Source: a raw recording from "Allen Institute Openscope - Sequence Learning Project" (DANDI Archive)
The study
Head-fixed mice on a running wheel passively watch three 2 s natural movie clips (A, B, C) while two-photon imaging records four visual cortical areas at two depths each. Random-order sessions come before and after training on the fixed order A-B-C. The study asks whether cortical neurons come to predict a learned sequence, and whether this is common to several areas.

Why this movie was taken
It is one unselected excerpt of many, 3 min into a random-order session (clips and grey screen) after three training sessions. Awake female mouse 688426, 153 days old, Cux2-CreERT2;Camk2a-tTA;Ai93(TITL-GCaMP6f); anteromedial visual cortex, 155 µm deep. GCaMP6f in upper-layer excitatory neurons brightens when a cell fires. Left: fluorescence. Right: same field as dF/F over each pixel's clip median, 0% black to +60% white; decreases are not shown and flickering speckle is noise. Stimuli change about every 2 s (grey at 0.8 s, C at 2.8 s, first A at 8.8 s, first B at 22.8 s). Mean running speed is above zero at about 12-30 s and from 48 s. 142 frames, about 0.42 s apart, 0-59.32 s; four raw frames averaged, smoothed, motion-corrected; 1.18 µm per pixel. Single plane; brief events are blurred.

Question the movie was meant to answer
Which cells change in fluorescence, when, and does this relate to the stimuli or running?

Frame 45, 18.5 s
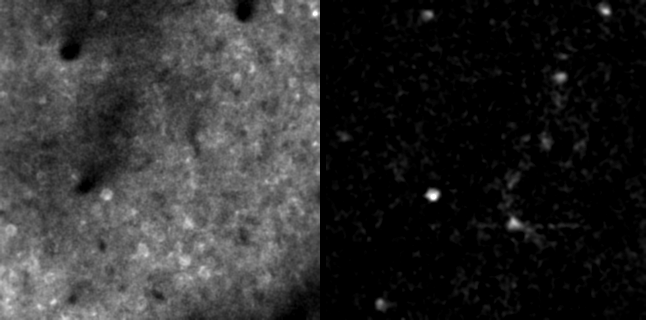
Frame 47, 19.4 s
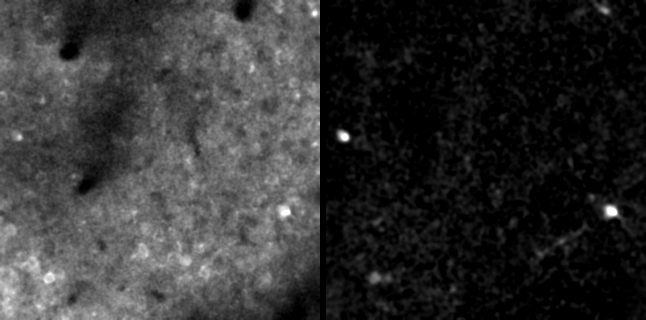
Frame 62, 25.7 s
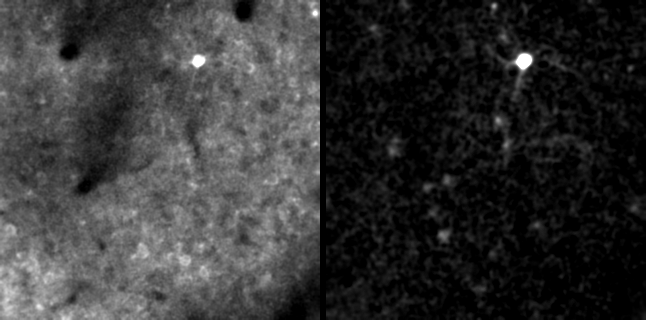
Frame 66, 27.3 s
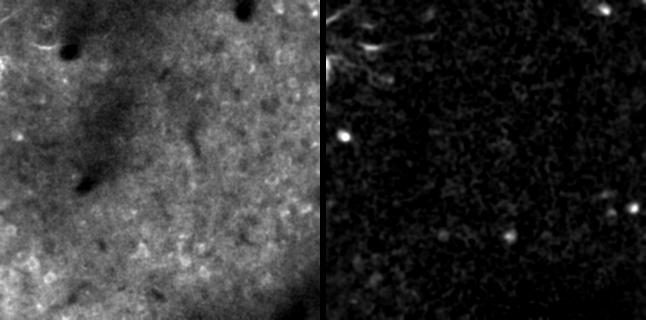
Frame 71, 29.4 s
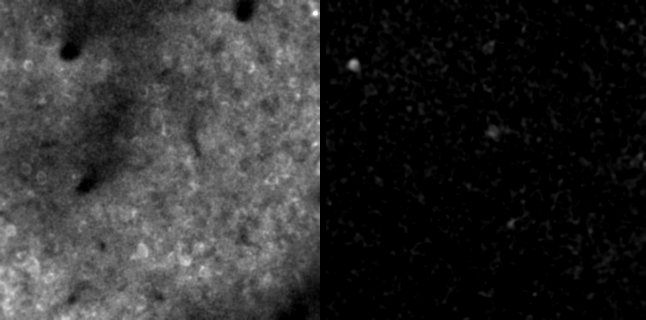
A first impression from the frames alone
A compact group of neighbouring neurons is active almost only during running or just before it. Seen: matched positions put the right-side soma active at 14.7-16.0, 17.2, 19.4, 49.2, 55.5 and 57.2 s, and its right-edge neighbour at 20.2, 22-24.4, 27.3-27.8, 52.6 and 55.1 s, all within reported running. A third neighbour is active at 47.1-48.4 s, starting just before reported running, and at 57.6 s. None stands out in the sampled frames of the 30-47 s rest. The notes treat running only as a population average. Inference: a local cluster may receive locomotion or arousal input, although other work finds anteromedial firing more often falls with speed during stimuli. There are only two bouts and the cells were chosen afterwards.

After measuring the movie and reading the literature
One running-linked neuron, not a shown local cluster
Of three neighbouring brain cells that seemed to fire together only when the mouse ran, one (very probably the same cell) kept that link in two other recordings of this mouse, but the other two did not, so a local "running cluster" is not supported.

The first reader saw three neighbouring somata in anteromedial cortex that seemed to fire almost only while the mouse ran, and suggested a local cluster with locomotion or arousal input.

First the limits. Only 3 s speed means and no pupil are available, so the cause cannot be tested. Each one-minute excerpt holds two running bouts.

The cells are real and separate, 20-26 µm apart. Two of three fit: A has 6 of 6 and B 5 of 5 event onsets in running bins, with nothing above z 2.6 at rest. The third, C, starts and peaks its first large event in a zero-speed bin. Only A passes a circular-shift test (p 0.014; B 0.16, C 0.18, trio 0.077). Lateral motion is at most 0.3 px.

The cluster is not supported. Running fills half the clip, the field is more active then even without A (p 0.042), and 18 of 61 ROIs are running-only. Running preference shows no distance-based clustering in 3 of 3 movies. Triplets are somewhat in excess (p 0.048 and 0.083), which speaks for the rival, though shuffles make at least one in 99% or 48% of runs. The three traces are uncorrelated.

Two other movies show the same field in the same mouse. The trio repeats in 0 of 2. An hour later B has no active frame in running and weak ones near rest; C is silent. Eight days earlier B is silent, C fires in both states and somata beside A fire only at rest. B and C are dim there, so their absence is weak evidence.

Soma A repeats in 2 of 2. Over three movies it is active in all six bouts, with 12 of 14 onsets in running; the two others lie in 1 cm/s bins. The two movies not used to choose it give p 0.056 and 0.042, combined 0.017. Against this: at z>8 the first rises to 0.218, and by selectivity A is tied with 12 cells, 4th of 11 and 2nd of 21, so it is not exceptional. In the earlier movie clips continue through rest while A is silent, so clips alone do not drive it. The field-wide rise is absent in those movies (p 0.36, 0.26), so it does not explain A.

This is ordinary biology. Stable locomotion correlation of single V1 neurons is known over 14 days (PMC5289925), and AM holds cells tuned positively and negatively to running (PMC8967903). Locomotion-related clusters are reported in V1 modules (PMC11888233), not found here. What is left is one AM cell in one mouse. Full-session traces with wheel and pupil data would settle what it follows.

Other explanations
1. Real local cluster with shared input, about 8%. For: A and B both only in running here; triplet excess p 0.048-0.083. Against: trace correlations A-B 0.09, A-C -0.02, B-C -0.11; C peaks at zero speed; no repeat of B or C in 2 movies (weak, cells dim); somata beside A fire only at rest in rec_16015382; distance-based clustering null in 3 of 3 movies. Small clusters could be missed.
2. Focus shift or motion, under 3% for A. Against: shift at most 0.3 px, near-equal image correlation, asynchronous transients with dendrites visible. Axial motion itself was not measured.
3. Clip response. Both large C events start 0.3 s after a B onset, but 7 of 9 B onsets give none: about 15% for C. A's six onsets fall in A, A, grey, B, C, grey: under 5% for A.
4. Field-wide rise in this clip. For: p 0.042 without A. It does not hold in the other two movies (p 0.36, 0.26), where A still does, so it may help B but does not explain A.
5. Movement or arousal rather than running. For: the 37 s event in a 1 cm/s bin and sparse firing at 45-59 cm/s. Cannot be separated.
6. A is a different neuron in each movie, about 10%. Against: offsets of 3 px or less, about 1% by chance.
7. Chance for A. With 2 bouts per movie, each test is weak; p 0.017 combined, one threshold failing. About 10-15%.

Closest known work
Nearest: PMC5289925 (opened, passages): single V1 neurons keep their locomotion correlation over 14 days. Same: a stable running link of a cell. Differs: V1, many cells. Left as new: only that one AM cell does so over 8 days.
PMC8967903 (opened, passages): Allen two-photon data including AM. Same: positively, negatively and non-monotonically speed-tuned cells in AM. Differs: AM net negative during stimuli; this clip leans positive, the other two do not. No fine-scale clustering in the passages read.
PMC11888233 (opened, passages; preprint): locomotion-modulated L2/3 clusters under M2- interpatches in V1. Same: the idea of clusters. Differs: V1, module scale, many cells; not detected here.
PMC9512619 (opened, passages): fidget-related cells across visual areas. Same: movement signals without running, possible for A. Differs: fidgets.
PMC12796763 (opened, passages): running enhances visual speed tuning in AM and PM. Differs: tuning, not grouping.
PMC4974656 (not opened; listed): weak spatial clustering of visual tuning in V1.

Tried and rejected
A check crashed in its clustering step and was rerun; a check failed on syntax; a registration that stalled was redone. The loose 126-spot list includes dendrites and noise peaks, so stricter lists (61, 29, 36 ROIs) were used. Calling A the top cell was narrowed: by index it is tied, 4th and 2nd. Running indices matched across movies gave rho 0.75 (n=9, p 0.02) for an hour later but 0.26 (n=10, p 0.46) for 8 days earlier, so running preference across 8 days is not shown for the population.

Could processing have produced it? Averaging four raw frames (0.42 s) blurs onsets but cannot confine events to running. Three-second speed means hide short movements and bout starts, so the "at rest" label of C at 47 s and A at 37 and 44.6 s is uncertain. The single plane could exchange cells by depth; lateral shift is excluded, axial is not measured. The dF/F panel hides decreases; traces here come from the raw panel. Display saturation caps A at about 65% in rec_16015382. One-minute excerpts with two bouts are the main limit.

